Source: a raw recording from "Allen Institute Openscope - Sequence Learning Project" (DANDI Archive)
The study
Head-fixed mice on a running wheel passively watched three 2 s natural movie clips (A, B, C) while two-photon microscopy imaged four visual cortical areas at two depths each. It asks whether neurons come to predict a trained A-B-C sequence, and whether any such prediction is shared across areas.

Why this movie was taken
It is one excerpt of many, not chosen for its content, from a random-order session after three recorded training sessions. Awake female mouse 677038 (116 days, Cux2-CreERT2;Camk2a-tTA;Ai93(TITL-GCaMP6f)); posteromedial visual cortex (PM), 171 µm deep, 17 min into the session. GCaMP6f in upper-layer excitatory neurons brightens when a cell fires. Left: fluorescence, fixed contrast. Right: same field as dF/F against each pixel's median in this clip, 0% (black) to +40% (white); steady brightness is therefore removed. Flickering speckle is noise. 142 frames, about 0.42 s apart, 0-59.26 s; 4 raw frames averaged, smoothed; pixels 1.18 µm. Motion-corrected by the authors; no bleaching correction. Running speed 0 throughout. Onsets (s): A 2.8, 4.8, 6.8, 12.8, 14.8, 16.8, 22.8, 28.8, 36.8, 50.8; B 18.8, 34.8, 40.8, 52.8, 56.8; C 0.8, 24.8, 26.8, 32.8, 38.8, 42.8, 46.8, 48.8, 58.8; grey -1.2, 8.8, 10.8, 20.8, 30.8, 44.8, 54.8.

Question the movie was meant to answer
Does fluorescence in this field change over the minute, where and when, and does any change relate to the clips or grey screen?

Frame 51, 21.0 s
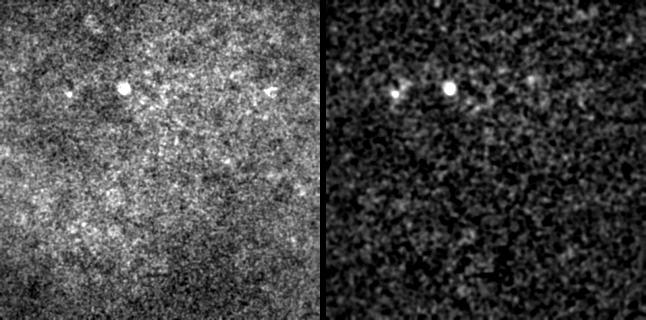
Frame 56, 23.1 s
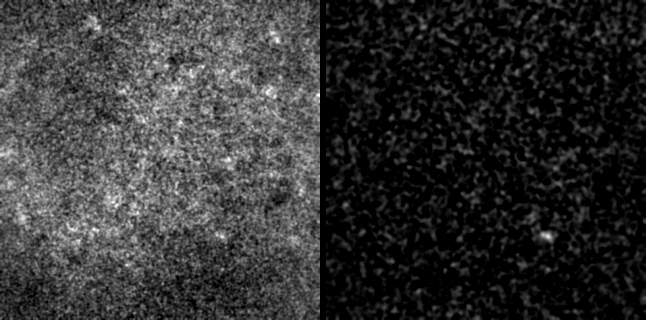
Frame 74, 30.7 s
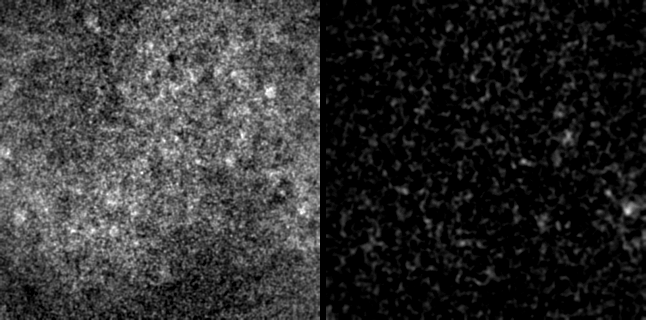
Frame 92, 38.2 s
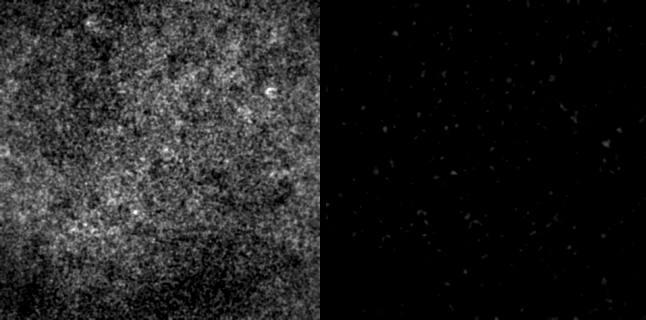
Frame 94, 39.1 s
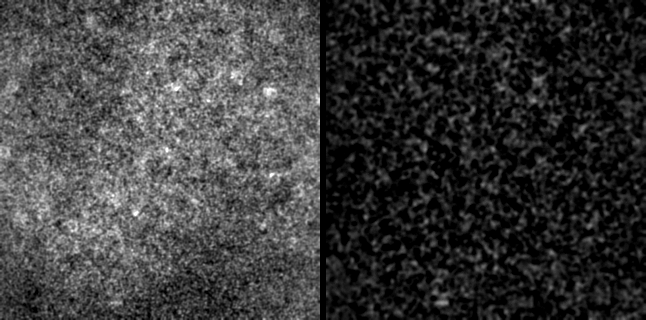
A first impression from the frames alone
The B-end response is weakest when B is followed by C, its trained successor. The notes treat this response as independent of what follows B, but amplitude splits by successor. It is strong or clear when B gives way to grey (21.0, 55.1 s) or A (37.0 s), weak when C follows (42.9 s), and absent the second time C follows (59.3 s). B to C is the trained transition, so suppression of an expected successor or enhancement by a violated one would give this pattern. There are only three events against two. A strong rival is sampling: the first frame after B ended fell at about +0.04 and +0.07 s in the two C cases and about +0.2 to +0.3 s in the others. However, the following frames, near +0.5 s, show no clear late response either. The onset of C could also interrupt the response.

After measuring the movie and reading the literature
A reliable spot's two weak trials prove little
A tiny spot in one mouse's visual cortex lit up at 4 of 5 endings of movie clip B, and although its two lowest responses were the two times clip C followed, one was close to the response before clip A once frame timing was allowed for, and the other was a single miss of a kind also seen a week earlier before a grey screen.

The tests this claim needs could not be run: all B clips of the session at raw frame rate, and a mixed-order session before training. What follows concerns one site and two B-C events.

The site is real and selective. It responded at 4 of 5 B ends, its four brightest frames of 142, while ends of A, C and grey produced nothing comparable. Registration to the same field a week earlier puts the same spot at the only strong B-end-locked site found there, responding at 5 of 6 B ends. Whether it is a soma or a process is not settled.

The successor split is there as a ranking: 2 of 2 events followed by C are the lowest of five. It weakens when the averaging is considered. Four raw frames are averaged into one, and the frame boundary falls differently after each B. A fixed-latency transient splits between two frames in the C cases. With equal three-frame sums the first C event is 0.67-1.01 of the event before A, depending on correction; a common-latency fit gives 29.3 +/- 6.1% for C and 32.1 +/- 5.4% for A. It remains about 2 SD below the two grey events, which counts against my reading, though A is low as well. An earlier sum of mine that made C and A equal used unequal windows and is withdrawn.

Averaging cannot produce the absence at 59.3 s: sampling predicts a visible signal, and focus was normal. The excerpt's end leaves about 0.9 s after that B, enough for the latency seen elsewhere. But it is one miss. A week earlier the site was near noise once before grey, robust to registration error, and it responded before A, grey and B. So 1 of 9 non-C events failed too.

Other evidence is mixed. Pooling sessions gives p = 0.036 in 11 of 12 variants (0.055 in the other) in favour of lower C responses; this is post hoc, mixes days and has two C events. Within this session p cannot fall below 0.1. In this clip successor is also confounded with time since the last B, although strong B-after-B responses a week earlier argue against adaptation. The training clip has only B-C, a running animal and a weaker match; its weak responses do not separate learning from day or state. An AM site in another mouse varies regardless of successor.

The nearest opened paper reports brief, precisely timed movie episodes with variable gain in V1 (PMC8397750); a V1 sequence study found no significant substitution error (PMC10849505). No paper on this dataset was found. Seen: a reliable B-end response and one unexplained miss. Untested: its cause. Learned successor modulation stays open at about 7%.

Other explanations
1. Learned suppression of the expected successor, or violation enhancement (about 8%). For: 2 of 2 C events lowest. Against: the first C event is 0.67-1.01 of B-A; a miss before grey, an untrained successor, in the earlier post-training session. No pre-training test.
2. Frame phase alone (about 4%). Accounts for most of the low peak at 42.9 s. Cannot explain 59.3 s: a 0.2 s latency predicts about 0.74 and 0.44 of maximum in frames 141-142; observed 0.1 and 0.7 z.
3. Adaptation from a recent B (about 8%). For: in this clip the two C events have the shortest onset intervals since the last B (6 and 4 s against 12, 16 and none in clip; rho about 0.9 on one set of sums), fully confounded with successor. Against: a week earlier B immediately after B gave 8.3 z, and the miss came with no B in the preceding 26 s of the clip.
4. Unlearned masking by C onset (about 5%). Would fit weak training-day B-C responses, but so would running, day, or a mismatched site; the clear 42.9 s event argues against full masking.
5. Motion or focus: not indicated for the missing event.

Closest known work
Nearest: PMC8397750 (opened in passages): V1 L2/3 responses to repeated natural clips are sparse, brief, precisely timed episodes whose gain varies by trial and by week. Same: a brief time-locked episode with variable gain. Differs: V1, one clip, no successor manipulation. What is left as new is only the untested successor split.
PMC10849505 (opened in passages): ABCD gratings in V1 L2/3 over days; no significant substitution error, elevated activity at an omitted element. Differs: gratings, V1, populations, and it tests the changed element rather than the end of the preceding one.
PMC12803279 (opened in passages): global predictability alters V1 responses to a deviant. Differs: response to the deviant itself.
PMC9981605 and PMC12696618 (not opened; search listing only): expectation violation in V1; sequence plasticity in ACC.

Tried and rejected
Unequal-window sums that made C equal A: withdrawn and replaced by equal three-frame sums and a common-latency fit. Radii and background corrections: C stays lowest of the five in nearly all, but the first C deficit against A runs from 33% to none. Adaptation: fits this clip, contradicted a week earlier. Training session as control: B-C only, weaker match (r = 0.69), mouse running, post-B peaks at most 3.0 z in 10 events, larger mean activity near A-B including 7.6 z at 52.5-53 s; not decisive, and weak B-C responses there would go in the direction of unlearned masking. Other B-end sites: none comparably strong in the two PM random-order movies. Mouse 703100 (AM), top site selected on non-C events: before C 7.4, 11.5, 6.7, 1.3; before others 6.4, 19.3, 2.2, 0.1, 23.3, 4.1 z (mean 6.7 v 9.2), too variable for a split. Mouse 680787 not opened: few B clips, none followed by C.

